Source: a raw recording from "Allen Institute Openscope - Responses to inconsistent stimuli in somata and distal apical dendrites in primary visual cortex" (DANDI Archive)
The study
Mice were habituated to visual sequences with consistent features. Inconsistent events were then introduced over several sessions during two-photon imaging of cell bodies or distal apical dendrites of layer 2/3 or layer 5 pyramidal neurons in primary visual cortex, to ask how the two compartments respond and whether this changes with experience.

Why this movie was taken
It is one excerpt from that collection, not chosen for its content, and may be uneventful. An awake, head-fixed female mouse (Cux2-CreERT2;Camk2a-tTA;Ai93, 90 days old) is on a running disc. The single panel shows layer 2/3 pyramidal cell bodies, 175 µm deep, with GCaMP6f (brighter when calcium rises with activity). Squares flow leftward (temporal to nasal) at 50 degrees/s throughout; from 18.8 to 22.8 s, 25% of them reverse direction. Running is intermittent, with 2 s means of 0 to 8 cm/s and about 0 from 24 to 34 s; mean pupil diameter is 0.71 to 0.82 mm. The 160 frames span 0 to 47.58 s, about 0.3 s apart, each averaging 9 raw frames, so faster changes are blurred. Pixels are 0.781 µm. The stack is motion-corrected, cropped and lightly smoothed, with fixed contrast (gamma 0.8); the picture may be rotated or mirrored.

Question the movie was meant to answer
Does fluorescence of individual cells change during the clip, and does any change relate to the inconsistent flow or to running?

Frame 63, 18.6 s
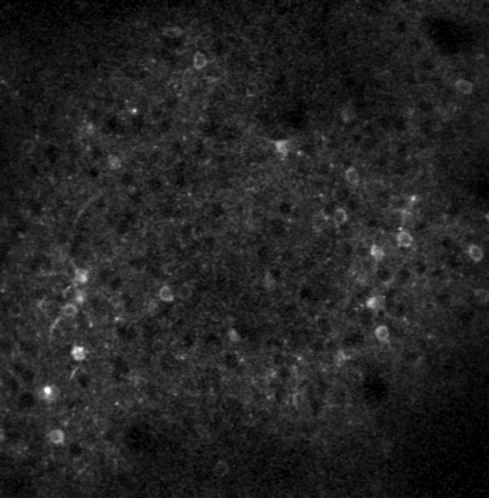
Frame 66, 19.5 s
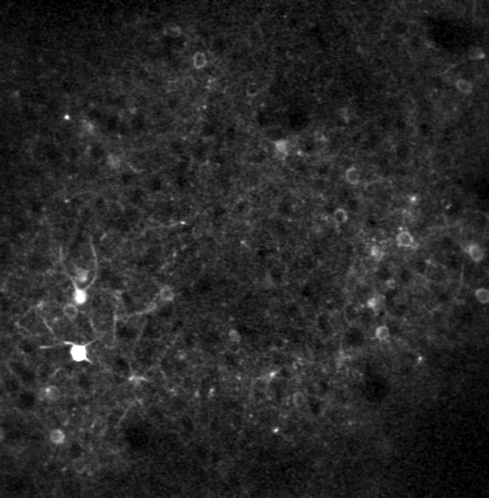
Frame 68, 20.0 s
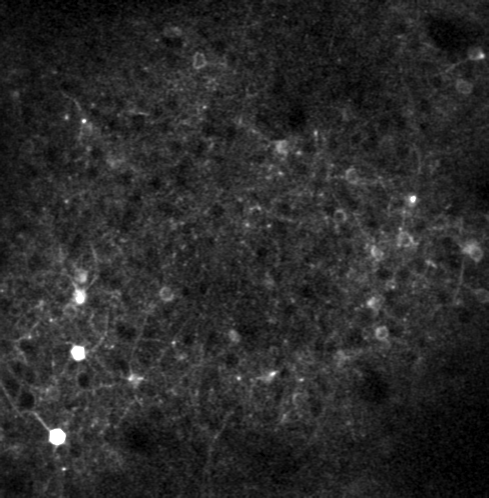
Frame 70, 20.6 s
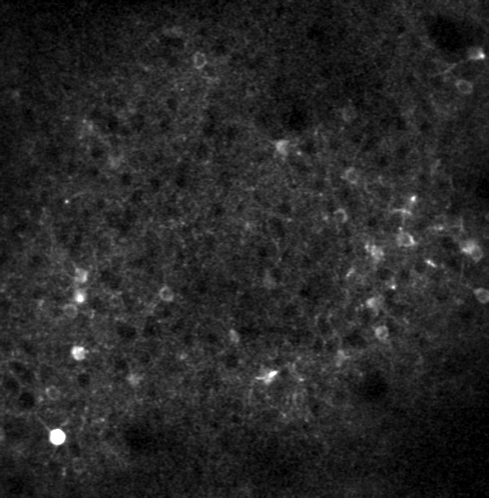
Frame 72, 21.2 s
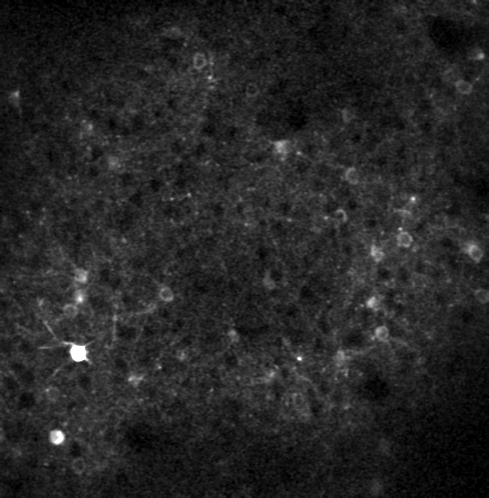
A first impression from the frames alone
One brief field-wide burst begins about 0.5 s after a quarter of the squares reverse, then ends while they are still reversed. Seen in frames: the field is nearly quiet at 18.9 s. From 19.5 to 20.6 s many cells and the neuropil brighten together, and by 22.1 s activity is back to its earlier level although the reversal lasts to 22.8 s. No other moment in the clip is as broad. Established: layer 2/3 responses to unexpected stimuli are known in this area, and running can raise responses. Inference: this is a transient change signal, perhaps carried by feedback or recurrent input and closed by inhibition or adaptation. Rivals are the running increase near the same time (2 to 7 cm/s), an arousal event, and aberrant synchronous events described in some GCaMP6 lines that share this tTA/Ai93 design. Staggered onsets over about 1 s fit the last rival poorly. There is one trial, and two later sessions of this mouse show no such burst.

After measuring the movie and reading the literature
Visual cortex flares briefly when flow reverses
On one occasion when a quarter of the moving squares suddenly reversed, this patch of mouse visual cortex brightened widely for about two seconds and then went quiet, which looks like a large single example of an average response already published from the same data.

The tests this claim most needs could not be run: the average of all reversals in the session, running at full rate, and a search for equally broad events elsewhere in the recording. What follows concerns one reversal in one movie.

The brightening is real. Pixels well above their own baseline rise from 0.2% to 4.3% within four frames of the reversal and return to 0.04% by 22.1 s, while the squares are still reversed; the most active other frame reaches 1.1%. Background rises 20%, against at most 9% elsewhere, and all 64 blocks of the field take part. Lateral movement is below 0.2 px and saturation negligible. How many cells join is less certain. My first count, 66 spots at once against 22 elsewhere, was inflated because the burst itself helped to choose the spots. Without the reversal window the count is 21 of 194, against 24 elsewhere; of 33 spots visible on the median image, 8 respond after the reversal and 1 before.

The best explanation is a layer 2/3 response to the onset of counter-flow. In this clip the step beats 120 of 120 other positions, and pooled over four other flow movies it exceeds random times (p 0.005 for pixels, 0.007 for background). But these movies disagree: one shows a clear rise, one a burst that started before the reversal with slight movement and pupil dilation, and two, from this same mouse, no significant rise. A pooled count of independently chosen spots is not significant (p 0.20), and one of the two quiet sessions has a broad event away from its reversal. So a reversal is neither sufficient nor necessary for a broad burst.

Running is the main rival, because speed rises near 20 s and correlates modestly with background. Against it as sole cause, a change from rest to the same speed at 34 s raises background only 7%, and the burst begins in the slower bin. Running may still amplify the response, as reported for halted gratings. Aberrant synchronous events, seen in one of seven mice of this genotype, recur every few seconds; this one does not.

Feedback, recurrence, inhibition and adaptation are all untested. Excerpting means we see a selected extreme, and averaging nine raw frames blurs the onset order, but neither could create the rise.

The dataset's analysis paper already reports that layer 2/3 cell bodies and dendrites respond to counter-flow onset and layer 5 does not; the data descriptor's Fig. 5c caption covers session 1 examples for this flow direction. Figures were not viewable. What is left is the breadth of one trial, which is not enough to claim anything new.

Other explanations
1. Running or arousal as sole cause (about 0.12); as amplifier, plausible and untested. For: 2 s running mean goes 2 to 7 cm/s around 20 s; run vs background r=0.45; 440889 session 1 burst began before reversal with slight movement and pupil dilation; 411424 session 3 background rises with running (r=0.73). Against: onset lies in the 18-20 s bin; the 0 to 7 cm/s change at 34 s gives at most +7.1% background and 0.53% pixels, and 2-6 s at 7-8 cm/s gives +7.3% and 0.45%, against +20.3% and 4.30%; pupil 0.75-0.79 mm. The 2 s means cannot order events within a bin.
2. Chance spontaneous broad event (about 0.08). For: 411424 session 3 has one at 42.4 s away from its reversal, 2.05% of pixels and 38 of 194 spots. Against: rank 0 of 120 here.
3. Aberrant synchronous events of GCaMP6 lines (about 0.03). For: 1 of 7 Cux2;Camk2a-tTA;Ai93 mice. Against: those are brief, stereotyped, 0.1-0.5 Hz; here one in 47.6 s, FWHM 1.8 s. No field potential or raw-rate test possible.
4. Motion, focus, light or processing artefact (about 0.02). For: 64 of 64 blocks rise together, and axial movement or light leak was not measured directly. Against: lateral shift <=0.2 px, structure-specific rises of about 1-3 dF/F with dendrites and staggered decay.

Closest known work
Nearest: PMC10860604 (opened): same dataset and stimulus, averaged L2/3 response to counter-flow onset. Left over here: only the size and breadth on one trial, and its decay within the reversal, which the paper's figure may already show. It reports little change across sessions, against reading sessions 2-3 as loss with experience.
PMC10192216 (opened): descriptor, example ROI traces at this event (caption).
PMC8655498 (opened): V1 responds to halted gratings in open loop, more during running; changes in running do not explain it. Electrophysiology, whole-stimulus halt.
PMC5604087 (opened): aberrant events in Ai93 lines, 1/7 Cux2 mice; repetitive and stereotyped.
PMC10950248 (not opened, abstract in search only): model of opposing V1 responses to flow perturbation.

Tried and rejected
My own spot counts: 66 against 22 was inflated by choosing spots from all frames; choosing without the reversal window gives 21 against 24, and the pooled spot test falls from p 0.0014 to 0.20. That choice is conservative, since it favours events elsewhere. Pixel and background measures, which need no spot choice, stand.
Response to the end of the reversal: spot step rank p 0.37, background 0.14; unsupported. Travelling wave: half-maximum times differ by at most one frame; faster waves cannot be excluded. Separate ensemble: overlaps below expectation, biased by spot choice, dropped. Loss with experience: flow direction and running differed between sessions, so not testable. Display and excerpting: contrast is fixed within a movie, so it cannot create the rise. Averaging 9 raw frames blurs onset order and could hide faster synchrony, but cannot create the rise. The clips contain a reversal by design, and this one was singled out by eye, so its size is a selected extreme.

